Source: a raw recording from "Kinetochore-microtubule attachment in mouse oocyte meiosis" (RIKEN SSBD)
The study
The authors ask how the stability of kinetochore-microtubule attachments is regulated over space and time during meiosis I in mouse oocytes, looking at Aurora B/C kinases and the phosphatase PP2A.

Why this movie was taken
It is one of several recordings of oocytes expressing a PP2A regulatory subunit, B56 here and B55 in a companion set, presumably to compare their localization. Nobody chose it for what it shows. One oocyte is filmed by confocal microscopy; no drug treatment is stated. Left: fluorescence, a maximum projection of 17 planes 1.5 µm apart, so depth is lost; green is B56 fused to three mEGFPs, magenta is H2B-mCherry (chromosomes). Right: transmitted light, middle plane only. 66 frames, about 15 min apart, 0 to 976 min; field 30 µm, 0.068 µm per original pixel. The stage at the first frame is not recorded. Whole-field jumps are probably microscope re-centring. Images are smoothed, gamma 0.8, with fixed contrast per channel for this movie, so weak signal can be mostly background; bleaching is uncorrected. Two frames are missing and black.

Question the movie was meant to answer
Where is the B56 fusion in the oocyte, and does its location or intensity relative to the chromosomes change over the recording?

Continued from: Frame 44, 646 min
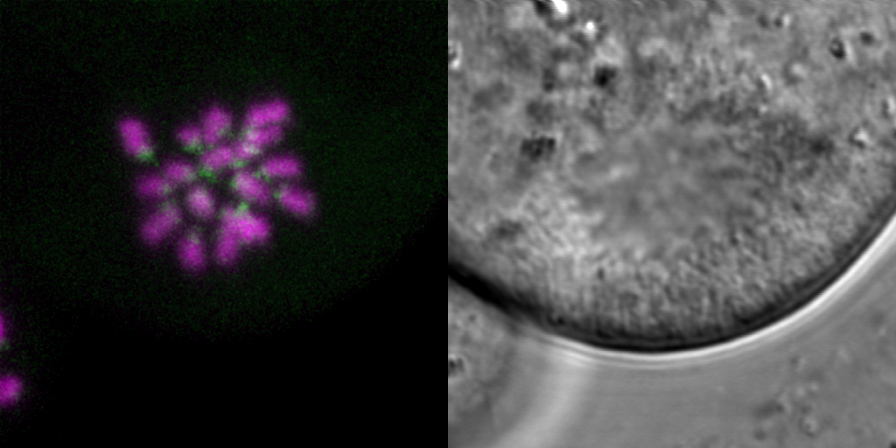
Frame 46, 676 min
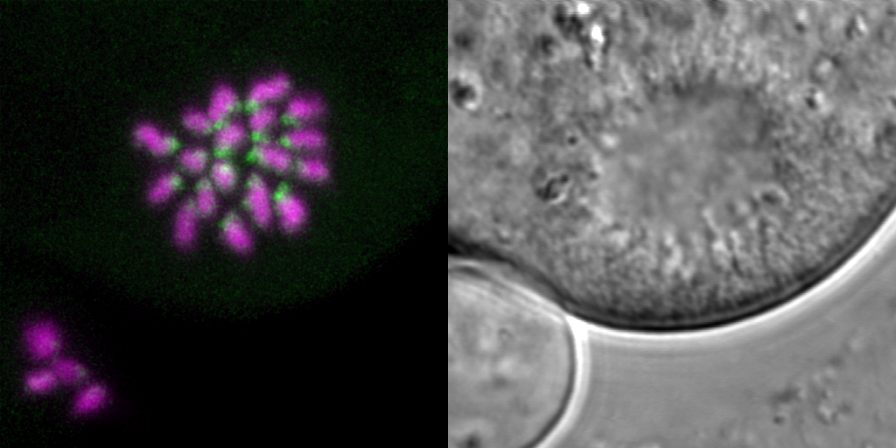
The oocyte is settling its chromosomes into what is probably a metaphase II plate seen end-on. The rosette keeps its span of about 13 by 12 µm but becomes more even, with about 18 bodies now separable, close to the 20 sister pairs expected. The spindle-like patch is rounder and better outlined, which supports the end-on view.

The outlying chromosome moved slightly closer to the rosette's centre, by less than 1 µm, its B56-marked end still leading, and now sits at the rim. Continued pulling through its kinetochore fits, though rotation could contribute.

B56-3mEGFP foci are sharper and brighter, about one per chromosome and mostly at inward tips. The total on chromosomes rose by about 70% in 30 min, against about 27% for H2B-mCherry, so a flatter view or better depth can explain only part of it and recruitment is probably continuing. Unlike in anaphase I, B56 is not being lost and sisters are not parting, as expected if the oocyte approaches its normal metaphase II arrest.

The polar body's rounded, separate outline suggests that cytokinesis is complete. It holds about four chromatin clumps, and its diffuse B56 is near background, well below the oocyte's.

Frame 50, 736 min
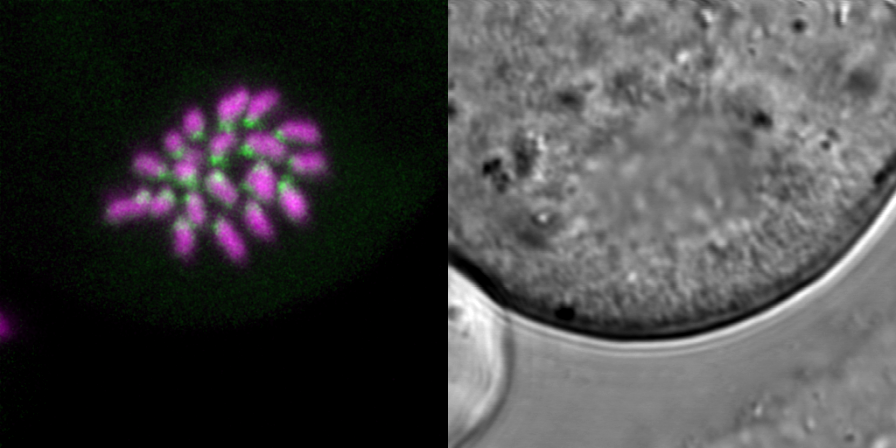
The oocyte is holding its metaphase II chromosomes in place, as expected for the arrest in which mouse eggs await fertilisation. About 19 bodies are separable, none has split into sisters, and there is no anaphase.

The rosette is less round, however: it has lengthened to about 15 µm while its height stays near 12 µm, and the spindle-like patch is also a more oblique oval. The spindle is probably tilting or rotating slowly, since several rim chromosomes on one side moved progressively around the centre; uneven chromosome movement could contribute. The likely outlier moved this way too, by about 4 µm, and remains at the rim about 7 µm from the centre. Its slight inward movement has therefore not continued, although its B56-marked end still faces the group.

B56-3mEGFP stays at inward tips, about one focus per chromosome, and its total on chromosomes is still creeping up, by roughly a fifth since 676 min, in step with little more than the H2B-mCherry signal. A weaker B56 signal also covers the chromosome bodies. Unlike its loss at anaphase I, this accumulation shows that plate formation alone does not remove B56. Attachments remain unseen.

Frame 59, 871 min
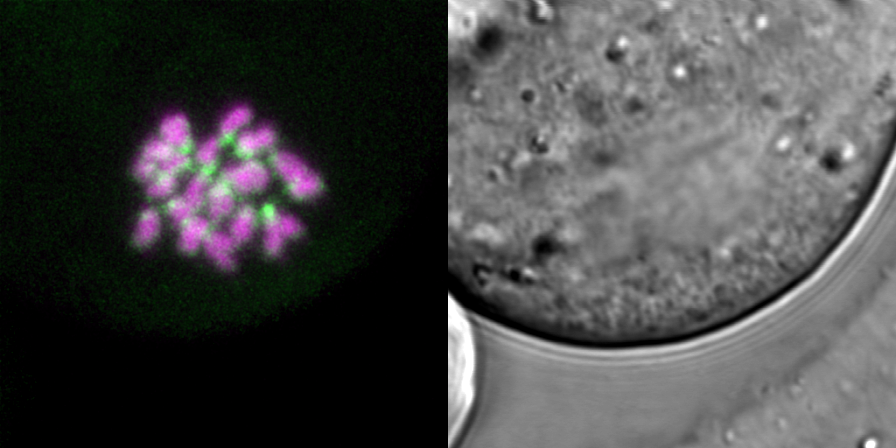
The oocyte remains in what looks like metaphase II arrest, but its spindle probably tilts, so the plate is no longer seen cleanly end-on. Until 826 min the chromosomes stay mostly separate and rearrange slowly. By 841 min those on one side begin to overlap, and by 871 min the array is a crowded 13 by 11 µm. The spindle-like patch becomes a more oblique oval with faint streaks, favouring tilt over chromosome clumping, although some disorganisation could contribute. There is no anaphase separation.

One rim chromosome appears as a single body at 826 min, two-lobed at 841 and V-shaped by 871. Its sister arms are probably splayed, since arm cohesin is normally lost at anaphase I, though a second chromosome could overlap it.

B56 keeps accumulating during the arrest: B56-3mEGFP on chromosomes rises by more than half between 736 and 871 min while the diffuse signal does not. Much of the gain lies along the chromosome bodies as well as at the foci. Chromatin adaptors could add to centromere binding; in other cells CDK1 activity promotes PP2A-B56 binding to RepoMan (PMC4703885). Continued synthesis of the fusion could contribute. Many foci blur after 841 min as chromosomes overlap, so dimming need not mean release. A bright focus persists at the V's apex, strengthening a centromeric or kinetochore location. There, PP2A-B56 could protect the remaining sister cohesion.

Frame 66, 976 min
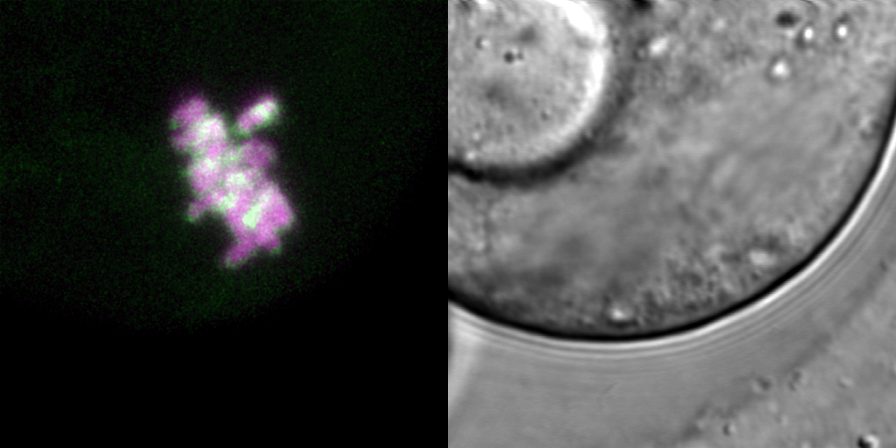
The oocyte still holds its chromosomes in metaphase II, but its spindle has turned until the plate is seen nearly edge-on. The turning is not smooth: the array narrows to an oblique band by 916 min, looks broader again at 931-961 min, and narrows once more in the last 15 min, to about 13 µm long and 5-7 µm wide. It lies across the axis of the elongated, streaked spindle region. This supports the earlier plate and tilt readings over clumping, and makes a bipolar spindle likely.

A large rounded body comes in alongside the spindle from 886 min. It lies in the oocyte's own cytoplasm, and through 931 min the polar body is still visible outside at another point of the edge, so it is not the polar body. It resembles the round inclusion that lay beside the germinal vesicle at the start, probably a vacuole or a droplet left by injection, so cytoplasm and spindle have shifted relative to each other.

One chromosome projects about 3 µm from the plate toward one pole from 961 min, carrying B56-3mEGFP; imperfect alignment is likelier than anaphase, as no second group separates.

B56-3mEGFP remains strong across the plate, with a bright patch probably continuing the V's apex focus. Its total has levelled off since about 890 min. Signal now covers whole chromosomes and not only points. Overlap in projection adds to this spread, but B56 on chromosome bodies was already evident when they lay apart. B56 thus stays chromosome-associated through the arrest, unlike at anaphase I.

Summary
A mouse oocyte leaves prophase arrest and completes meiosis I, directed by CDK1, condensins, spindle microtubules and probably APC/C-separase, none of them labelled here. The nuclear envelope broke down by 15 min. Bivalents were resolved by 60 min and scattered until about 105 min, probably pushed by a growing microtubule ball. They were stretched along a common axis by 195–210 min and formed a belt by 255 min. Homologs separated between 360 and 375 min, and the oocyte extruded an unusually broad polar body around 390–420 min. The retained chromosomes stayed condensed without a visible nucleus, spread from 450 to 480 min, regathered by 511 min and formed a rosette by 601–676 min. No second anaphase followed, as expected for metaphase II arrest. By 976 min they lay in a nearly edge-on plate, which supports reading the rosette as an end-on view. PP2A-B56 probably counters Aurora B/C at kinetochores and protects centromeric cohesin, but this movie shows only where the fusion goes, not attachments or phosphatase activity.

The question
The movie answers this clearly for location and relative change. B56 is kept partly out of the germinal vesicle, then diffuse until the first faint foci at 105–120 min. It accumulates at bivalent tips to a metaphase I peak near 345 min. It is about a third lower at 375 min, still a weak row on the departing homologs at 390 min, and undetectable on the retained chromosomes at 420 min. It returns as about ten foci by 450 min and then rises steadily, to roughly six times the metaphase I peak by 826–961 min, while the diffuse pool does not grow and H2B-mCherry only doubles. Late signal covers chromosome bodies as well as centromere-like foci. Three other B56 oocytes show the same rise, one while its plate was mostly edge-on, so viewing angle is not the cause; the one B55 oocyte examined shows essentially no chromosomal foci. Continued synthesis of the fusion may contribute to the rise. Centromeres and kinetochores are unmarked, and the brightest late foci approach the display limit.

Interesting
1. A B56 streak appears between the dividing compartments at 390 min, condenses by 420 min, remains as a rod at 511 min and is gone by 526 min. It is probably midzone and midbody, suggesting a role in cytokinesis, and compact off-chromosome B56 bodies appear around division in three other B56 oocytes. I am fairly confident of the structure, not its function. Tubulin and MKLP1 co-imaging, KIF4A depletion and a B56 mutant unable to bind its partners would test this.

2. The first B56 foci came about 45–60 min after bivalents dispersed in meiosis I, but were present as the chromosome mass first loosened in meiosis II, and B56 then climbed far above its metaphase I level and spread onto chromosome bodies. Recruiters may already be present by then, and a chromatin adaptor such as RepoMan might add to them. Confidence is high for the rise, moderate for its cause, because expression of the fusion may have risen too. Quantifying B56 against BubR1, SGO2, RepoMan and total fusion would separate these.

3. A lone chromosome rejoined the group by 511 min with its B56-marked edge leading, suggesting kinetochore-led transport. Confidence is low to moderate, since rotation could mimic it. Three-dimensional tracking at one-minute intervals with labelled kinetochores and microtubules would test this.

